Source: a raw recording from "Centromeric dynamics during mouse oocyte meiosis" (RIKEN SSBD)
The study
Confocal time-lapses of mouse oocytes on SUMO, PIAS ligases, Sgo2 and PP2A at centromeres, and on centromeric cohesion.

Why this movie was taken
It is one of several recordings of oocytes expressing mNeonGreen-PIAS1-CENP-C, deposited beside others expressing mNeonGreen-CENP-C without PIAS1. PIAS1 is a SUMO ligase and CENP-C a centromere protein, so the fusion was presumably made to place the ligase at centromeres, with CENP-C alone as control; the record does not say so. Left panel: fluorescence, a maximum projection of 10 planes 2.7 µm apart, with the fusion in green and H2B-mCherry (chromosomes) in magenta. Right panel: transmitted light, middle plane only. Each field is 30 µm wide (0.068 µm per pixel in the original). 59 frames, about 15 min apart, 0 to 872.7 min; the meiotic stage at time 0 is not recorded. One frame is missing and black. Whole-field jumps are probably re-centring. Contrast is fixed per channel and bleaching uncorrected, so brightness changes need caution. Depth is flattened, objects can leave the field or the stack, and fast events can fall between frames.
Question the movie was meant to answer (inferred): how do the chromosomes and the green fusion signal behave over time during meiosis in an oocyte expressing PIAS1 fused to CENP-C?

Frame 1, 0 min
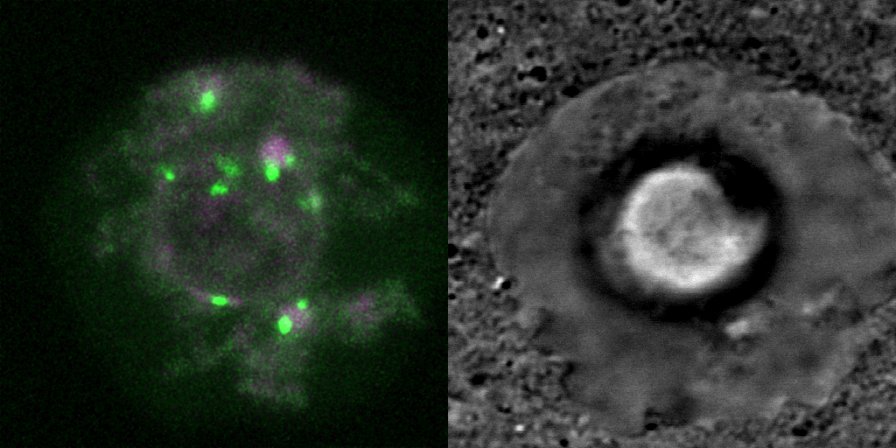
This is a fully grown or nearly grown mouse oocyte still in prophase I arrest, with its large nucleus, the germinal vesicle, intact. In transmitted light the smooth nucleoplasm is sharply bounded from granular cytoplasm and surrounds one big, compact nucleolus, so the envelope has not broken down.

The nucleus should hold 20 bivalents, homologous pairs joined by crossovers and by cohesin between sister chromatids. On resumption, CDK1 activity normally dissolves the envelope, chromosomes condense, and a spindle aligns them. Separase then cuts arm cohesin at anaphase I, while Sgo2-PP2A protects centromeric cohesin so that sisters stay together until meiosis II. Tethering PIAS1 to CENP-C presumably tests whether extra SUMO ligase at centromeres disturbs this.

For now, H2B shows decondensed chromatin: a faint rim around the nucleolus, diffuse patches extending outward and a few denser clumps. The fusion concentrates in roughly ten foci of unequal size, several against the nucleolus or beside the clumps, which are probably chromocentres of pericentromeric heterochromatin. Far fewer foci than the 40 expected centromeres (each a sister pair) suggests clustering, typical of mouse prophase nuclei, though overlap in projection and dim foci also lower the count. A weaker fusion haze follows the chromatin, perhaps from excess protein.

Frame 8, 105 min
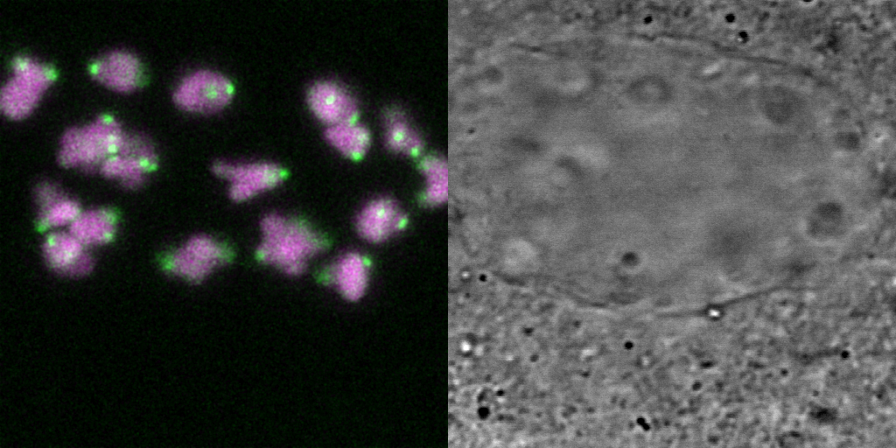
The oocyte has resumed meiosis. The germinal vesicle is still intact at 30 min. By 45 min the nucleolus and the smooth nuclear border are gone, the diffuse fusion signal has dropped and chromatin has condensed into a shell about 18 µm across, so envelope breakdown fell between those times, presumably driven by CDK1. Already at 30 min the fusion marks more and smaller foci around the nucleolus, suggesting that clustered centromeres were separating as chromatin began to condense.

The condensed chromatin resolves into compact bodies by 75 min, which then disperse rather than congress: their group spans roughly 20 µm at 75 min and reaches both field edges, at least 30 µm, by 105 min, with no metaphase plate. The granule-free zone, bordered by thin membrane-like lines, lengthens with them. A growing microtubule array probably pushes them outward, but tubulin is unlabelled.

The fusion now forms small foci on the chromosomes, at opposite ends of several. This fits intact bivalents with their homologous centromeres facing apart, although some bodies overlap. It also coats the chromosome arms, at roughly two-thirds of the foci's own contrast, so part of it still binds chromatin away from centromeres. The haze between chromosomes has gone, probably diluted into cytoplasm.

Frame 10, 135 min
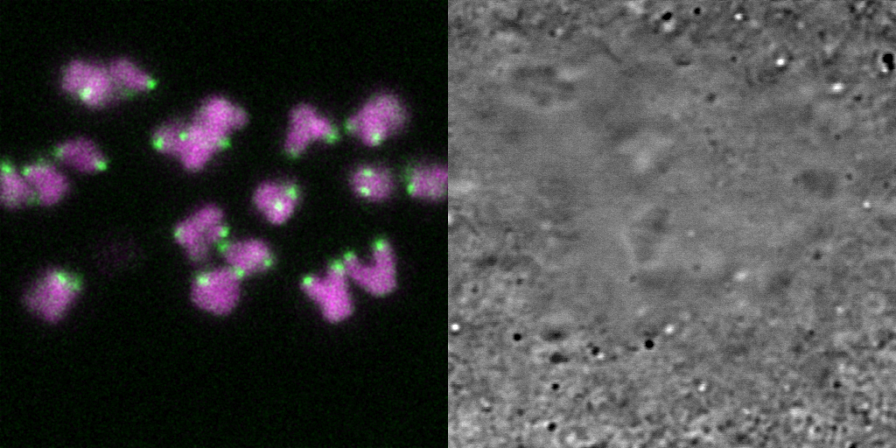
The oocyte stays in early prometaphase I, with its bivalents still scattered to both sides of the field and no plate formed. Neighbours regroup between frames 15 min apart, faster than I can follow individually.

The bivalents are now easier to read. Several are V- or heart-shaped with a fusion focus at each tip, as expected for telocentric mouse homologues joined by a crossover away from their centromeres. The paired foci often sit on the same side rather than at opposite ends, so these bivalents are probably not yet stretched between spindle poles.

Many peripheral bivalents point their centromeres inward and their arms outward, although central ones vary. In other mouse oocyte studies, a similar layout forms as arms are pushed to the surface of the microtubule mass, so this is a plausible cause here.

The membrane-like borders fade by 120 min and are lost at 135 min, perhaps through dispersal of envelope remnants, but a shift of the single transmitted plane could also hide them.

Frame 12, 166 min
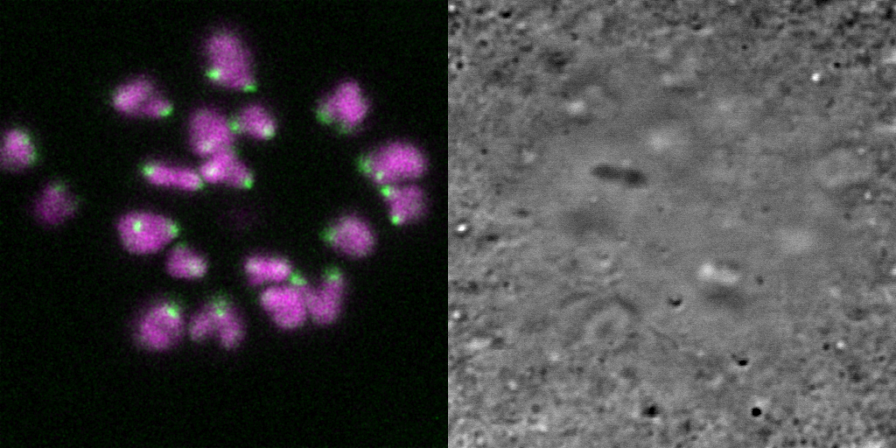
The oocyte is still in prometaphase I, but its bivalents have gone from a scattered band to a rough ring about 20 µm across, with two outliers to one side. The centre is partly empty by 166 min, and no plate has formed. I count about 19 bodies, close to the expected 20, so most are probably still paired homologues.

Most bivalents around the rim have fusion foci facing the middle and arms facing out, strengthening the layout seen at 135 min. This fits arms pushed to the surface of a central microtubule mass while kinetochores contact it; in other mouse oocytes a similar "prometaphase belt" precedes alignment (PMC12457643). Flattened depth cannot tell a belt from a shell.

One bivalent on the ring's inner side is now a rod about 4 µm long with a focus at each end, and a shorter one may be similar. Both could be early stretching between opposite poles, or just V-shaped bivalents seen from another angle. Centromere foci persist, but the fusion along the arms has fallen by about 40% since 105 min, against roughly 10% for the foci. The fusion is therefore probably leaving the arms rather than only bleaching, although the brightest early foci are clipped.

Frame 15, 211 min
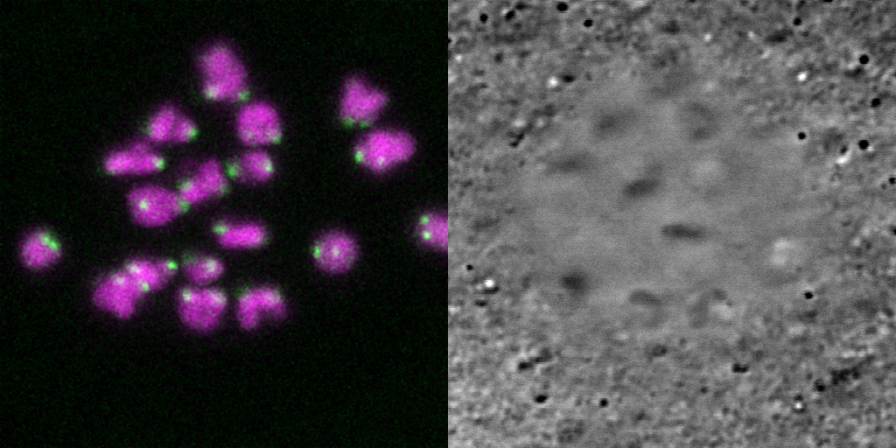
The oocyte remains in prometaphase I, with bivalents still rearranging and no plate formed. The ring seen at 166 min did not last: the bivalents fell into two loose groups either side of an open channel at 181 min, and by 211 min several again lay in the middle. This weakens my prometaphase-belt reading; a shifting shell around a microtubule mass fits at least as well.

Several inner bivalents now have fusion foci separated along a similar axis, across the field, and some are short rods. A shared axis suggests kinetochores beginning to respond to a bipolarising spindle, which takes hours in other mouse oocytes, where many acentriolar organising centres sort into poles. Outer bivalents still mostly point their centromeres inward, so most are probably not bioriented.

About 18 bodies are visible, none clearly split, so arm cohesion appears intact. The fusion stays brightest at centromeres while its arm signal keeps fading. Almost three hours after envelope breakdown, incomplete alignment alone does not show a PIAS1 effect.

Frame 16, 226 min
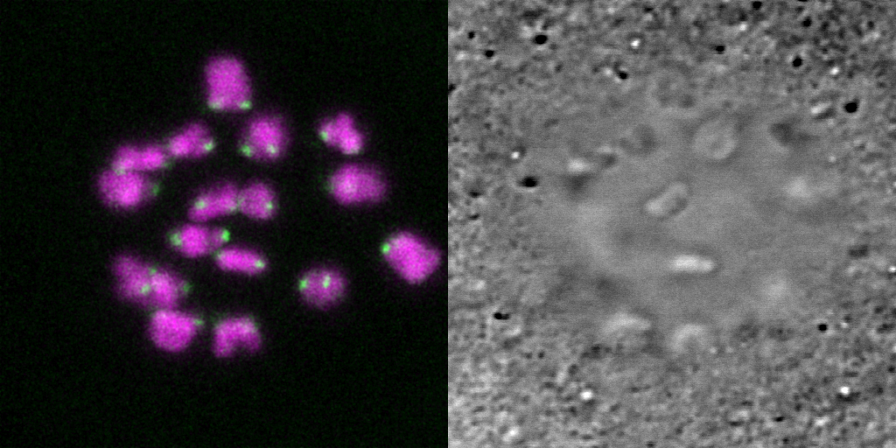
The oocyte stays in prometaphase I, but its bivalents now move less. Much of the outer arrangement from 211 min is still recognisable at 226 min, whereas earlier neighbours regrouped between frames. The microtubule mass underneath may be steadying as kinetochores gain attachments, though one quiet interval is weak evidence.

The inner bivalents give the clearest sign of pulling. Three or four lie close together with fusion foci at or near opposite ends, roughly 3 µm apart, along similar axes. In one, a centromere sits at the tip of a narrow neck beyond the main chromatin body, as if tension is drawing it outward while the homologues stay linked. This strengthens the idea of early biorientation here, although orientation in depth could mimic it.

Most outer bivalents still face their centromeres inward, so congression remains incomplete and no plate has formed. I count about 17 bodies; the outlier seen beside the group at 211 min has either joined it or left the field. No bivalent has clearly split, and the fusion remains centromeric.

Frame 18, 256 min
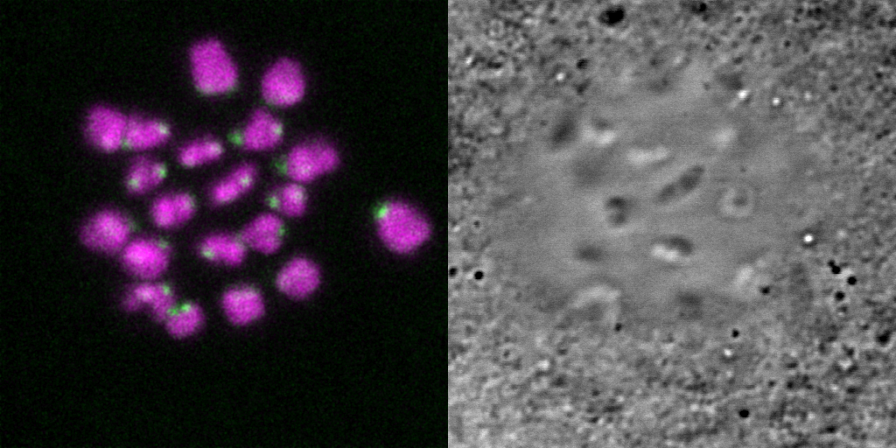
The oocyte is still in prometaphase I, but more of its bivalents now appear to be under opposing pulls. About eight lie inside the group at 256 min, against three or four at 226 min. Several are short rods or carry fusion foci at opposite ends, with axes running roughly the same way. That shared direction is what a bipolarising spindle would impose, probably as more kinetochores attach to opposite poles. Beside a few bivalents, a focus sits just outside the main chromatin body, consistent with a centromere being drawn out under tension.

Rim bivalents also shift inward, slightly narrowing the main group, while one outlier stays roughly 8 µm from its nearest neighbour, its centromeres facing inward. The interior bivalents remain spread out, so no plate has formed.

I can now count 20 bodies, so the lower counts in recent notes probably reflected overlap or bivalents out of range. This supports homologues remaining joined. Some foci look weaker, but depth or bleaching could explain that.

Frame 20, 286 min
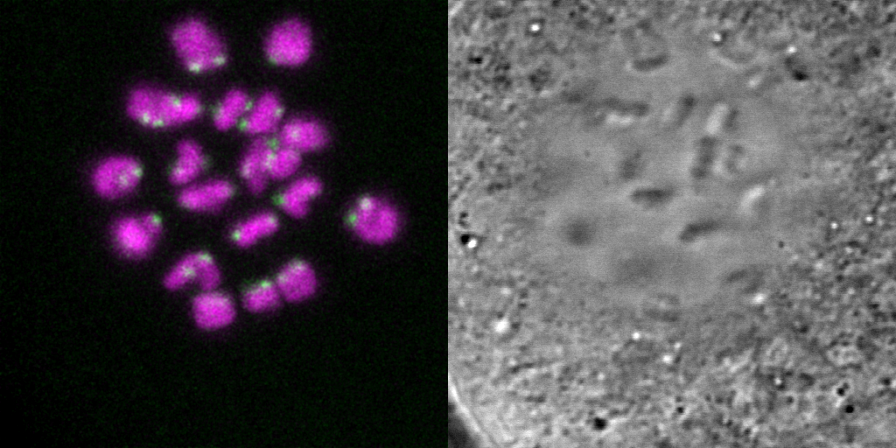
The oocyte remains in prometaphase I, and its bivalents gain order and then partly lose it. By 271 min, about five inner bivalents carry fusion foci near opposite ends along similar axes, up to 3 µm apart, which supports opposing pulls from a bipolarising spindle. By 286 min, two neighbouring inner rods still share that direction, but others lie bent or at different angles, and three crowd together. Their attachments are therefore probably not yet stable. In other mouse oocytes, homologues undergo repeated rounds of attachment and correction, helped by Aurora B/C kinases, though rotation in depth could look similar.

The outlier is now being gathered in: its distance to the nearest bivalent falls from about 8 to 5 µm, with its foci facing the group. Kinetochores pulled along microtubules could do this.

I again count about 20 bodies, so homologues appear joined, and the fusion stays centromeric. No plate has formed about four hours after envelope breakdown, which alone does not establish a PIAS1 effect.

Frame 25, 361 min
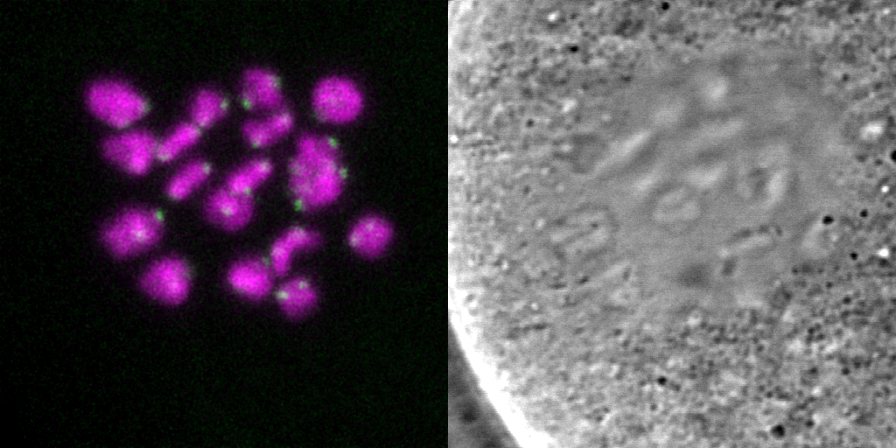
The oocyte is still in prometaphase I, but its inner bivalents now hold a common axis more steadily. From two aligned rods at 286 min, the group reaches about five near-parallel rods by 346 min, and at least four at 361 min. Those with resolvable fusion foci carry them at or near opposite ends, and some rods reach 4 µm. This strengthens the case for opposing pulls by a bipolar spindle.

The shared axis also turns by roughly 40° between 316 and 361 min, mostly in the last 30 min, with the rods keeping step. That fits bivalents held in one structure, although the whole oocyte may be turning.

The gathering-in seen at 286 min continues: the group narrows from about 21 µm across to 16–17 µm by 316–331 min, and no bivalent then lies more than about 5 µm from a neighbour. It loosens again by 361 min, when one bivalent sits slightly apart, perhaps not the former outlier. The rods remain staggered along their axis, and rounder bivalents, many with inward-facing centromeres, still surround them, so there is no plate. About 18 bodies are visible, some overlapping, with no sign of homologue separation and the fusion still centromeric. Incomplete alignment about five hours after envelope breakdown does not yet establish a delay.

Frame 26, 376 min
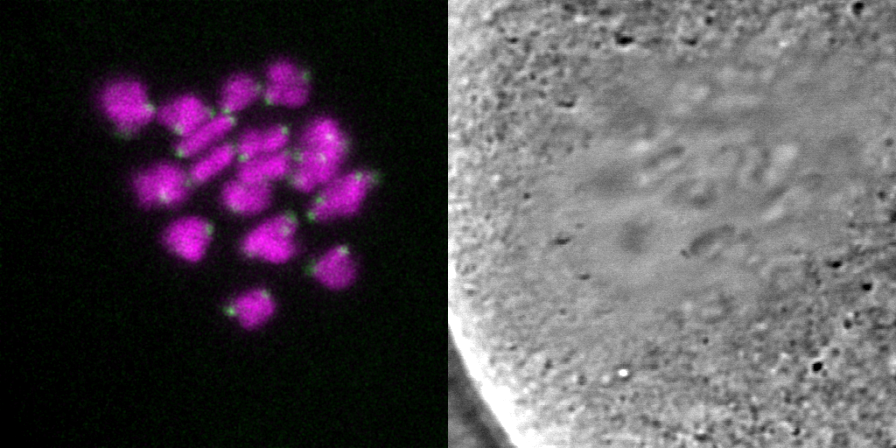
The oocyte is still in prometaphase I, but its inner bivalents now lie closer together and look like the best candidates yet for stable biorientation. At least four near-parallel rods, two of them side by side, sit where the group was more open at 361 min. Those with clear fusion foci carry them at opposite tips, about 3 to 4 µm apart.

Their shared axis has stayed within a few degrees since 361 min, so the turn I described earlier has paused. This supports opposing pulls along a steadier spindle axis, although the spindle itself is unlabelled.

The rods remain staggered over several micrometres along that axis, and rounder bivalents, several with inward-facing centromeres, still surround them, so there is no plate. One elongated body at the group's edge carries three foci, probably from overlapping bivalents, though separated sister centromeres cannot be excluded. I count about 17 or 18 bodies, with no visible homologue separation and the fusion still centromeric.

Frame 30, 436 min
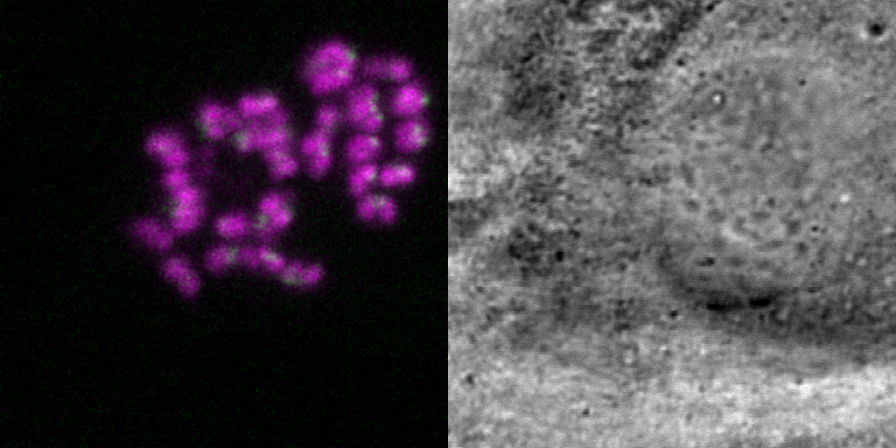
The oocyte has entered anaphase I: its homologues are very probably separating. Bivalents remain thick and recognisable at 406 min, but by 421 min they give way to many thinner bodies sharing one axis, some with fusion foci at their outward ends. By 436 min two chromosome sets lie about 10 µm apart, with similar total H2B signal, as expected of an even split. Separase cleavage of arm cohesin is the likely trigger, about six hours after envelope breakdown.

No tight plate appeared beforehand, and the rods' axes diverged again by 391–406 min, so the stable alignment I suggested at 376 min did not last. Anaphase may have begun with incomplete alignment, although 15 min gaps and flattened depth could hide a brief plate.

Several bodies now have two lobes with fusion signal between them, as expected for sister chromatids still joined at centromeres. I resolve about 25 of 40 expected dyads, so single chromatids cannot be excluded. A crease now curves around part of the chromosomes, probably cortex being reshaped as cytokinesis begins. The looser set lies toward the cell margin seen until 421 min, which makes it the likelier polar-body set, but the transmitted view changes too abruptly to settle this.

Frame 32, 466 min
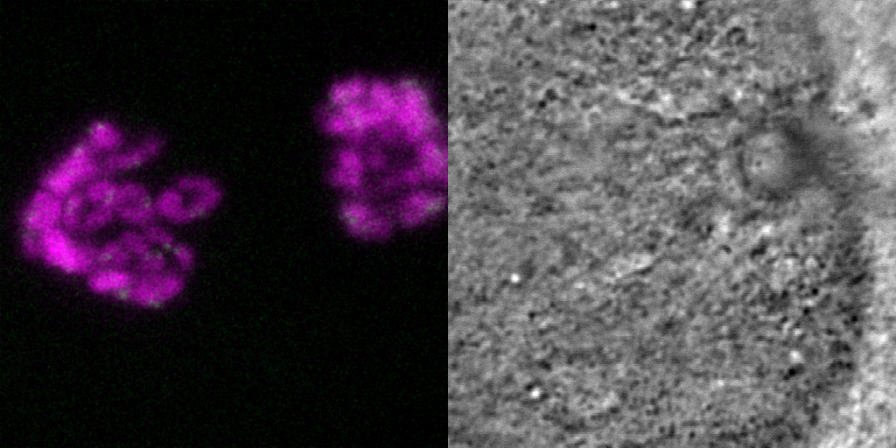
The oocyte completes the separation of its homologues and appears to enter telophase I. Its two chromosome sets move from about 10 µm apart at 436 min to roughly 14 µm at 451 min and 19 µm at 466 min, with no lagging chromosome or bridge visible between them. This confirms anaphase I. Spindle elongation probably drives much of the movement, though tubulin is unlabelled.

One set now lies inside a rounded cell outline, while the other straddles and passes beyond its margin, so the two are being parted into separate cells. The enclosed set is the looser one, nearer the cell margin before anaphase, and so the better candidate for the first polar body, though neither cell is seen whole. A smooth, rounded domain at the boundary between the sets shrinks from about 7 to 4–5 µm between 451 and 466 min, perhaps a closing cytokinetic neck, but a shifted transmitted plane could look similar.

The enclosed chromosomes crowd into a crescent, with swollen outlines and several ring-like profiles. Clumping, curled arms or partial decondensation as CDK1 activity dips could each explain this. Fusion foci remain on both sets but are faint, and bleaching may contribute. Overlap prevents counting dyads or judging sister cohesion.

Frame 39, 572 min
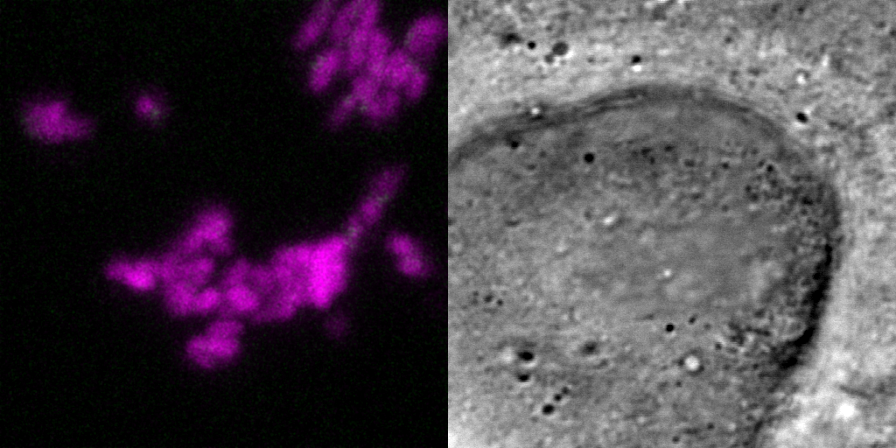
The oocyte has divided into two unequal cells and passes from telophase I towards meiosis II, without either cell visibly rebuilding a nucleus. At 482–497 min a rounded cell about 35 µm across, roughly half the width I estimate for the oocyte from its margin before anaphase, encloses the crescent of chromosomes. It is therefore very probably the first polar body, and a large one, though it may be flattened. Its crescent opens by 542–572 min into an irregular clump about 16 µm long, so the earlier swelling more likely reflected clumping or curled arms than decondensation.

The other set, outside that outline and so probably the oocyte's own, behaves differently. It is compact at 482 min, loosens by 512 min, and by 542 min about ten separate bodies are scattered across the field. By 572 min many rods regroup, roughly parallel, as if gathered by a forming meiosis II spindle. Some strays overlie the polar body's outline and could belong to either cell.

The fusion also parts ways with the two sets: foci persist faintly on the oocyte's chromosomes but become nearly undetectable on the polar body's clump by 527 min. H2B is at least as bright there, so depth or bleaching alone is an unlikely cause; loss or dispersal in the polar body is more likely. Dyads and single chromatids cannot be distinguished reliably, leaving sister cohesion unresolved.

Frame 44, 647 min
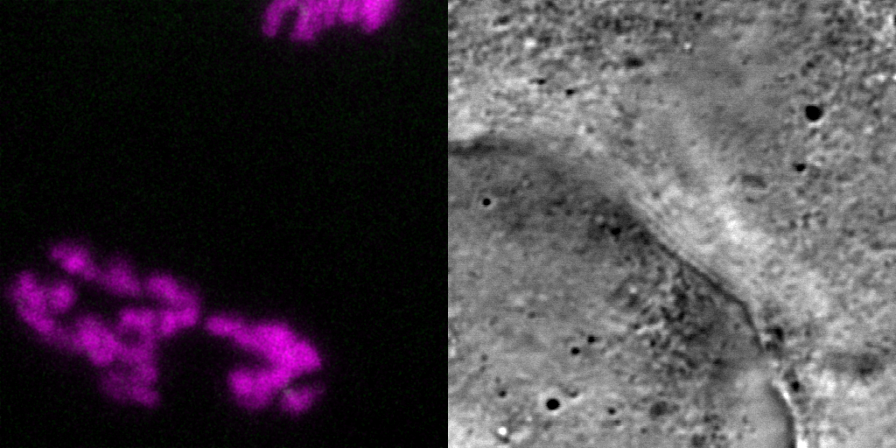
The oocyte appears to progress into meiosis II, while the polar body's chromosomes become nearly static. The oocyte's rods grouped at 572 min loosen briefly at 602 min, then form a parallel array by 617–632 min, about 9 µm wide, which a bipolar spindle could impose. It resembles a loose metaphase II plate, but the field edge cuts it off at 647 min. Granular cytoplasm now surrounds the rods' side, beyond the rounded border enclosing the other set, as expected if they lie in the oocyte.

The polar body's chromosomes divide into an open chain and a C-shaped clump by 602 min, then largely keep that layout, as expected of a cell without an active spindle.

Strays dwindle until none remains isolated in view, through rejoining or leaving range. Faint fusion foci still mark the array through 632 min, while the polar body's chromosomes carry almost none despite similar H2B brightness. That contrast favours loss or dispersal of the fusion in the polar body over bleaching alone. The apparent loss from the array at 647 min mostly reflects its leaving the field. Sister cohesion remains unresolved.

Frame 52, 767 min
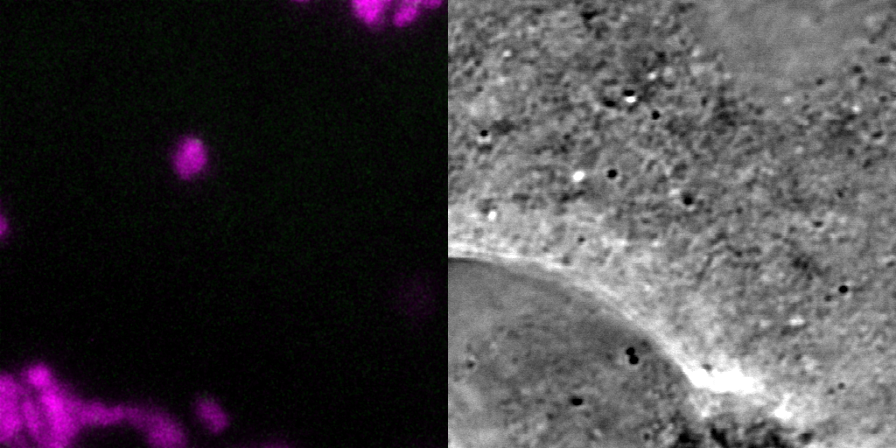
The oocyte appears to hold a meiosis II spindle without full alignment, and no anaphase II is visible. At 662 min its rods form a parallel array beside a smooth, granule-poor zone that persists through 722 min, as expected of a spindle excluding organelles. The array then mostly leaves view, so a stable metaphase II arrest cannot be confirmed.

Several chromosomes lie off this array. One body sits about 3 µm from it at 692 min; probably the same body is about 11 µm away at 707 min and still isolated at 767 min. It may have lost or never gained stable attachment, although depth could hide its path. Other strays appear on the oocyte's side of the border, so those lost earlier need not have rejoined. Faint fusion signal marks some strays, but dyads and single chromatids remain indistinguishable. Premature loss of sister cohesion is therefore possible but unproven.

The polar body's clump and chain largely keep their layout, with modest compaction, supporting an inactive spindle there.

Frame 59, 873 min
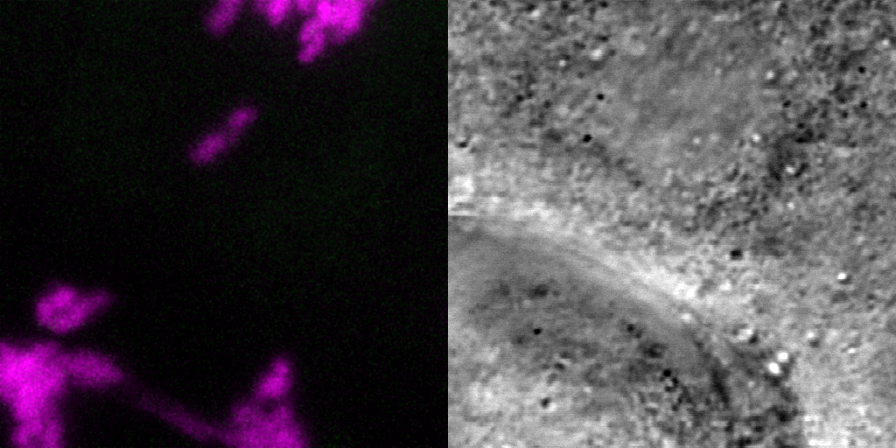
The oocyte appears to remain arrested in meiosis II, with its spindle persisting but alignment still incomplete. The array returns to view as parallel rods at 782 min and stays undivided through 873 min, about seven hours after anaphase I, although the field edge still hides part of it. A smooth, granule-poor zone reaches from the array toward the cell margin, supporting a spindle there. Its absence at 843–858 min is probably a focal-plane shift.

Two stray chromosomes draw together from about 9 µm apart at 782 min to 4 µm at 797 min, and then lie end to end beside or over this zone at 873 min, probably held near a spindle pole. They remain about 6 µm from the array. Their lobed shapes could be dyads or bent single chromatids; with fusion signal undetectable, the effect of PIAS1 on sister cohesion remains unresolved.

In the polar body, a thin chromatin thread links two otherwise stable masses. Another body moves past the clump after 813 min, but flattened depth leaves its cell uncertain.

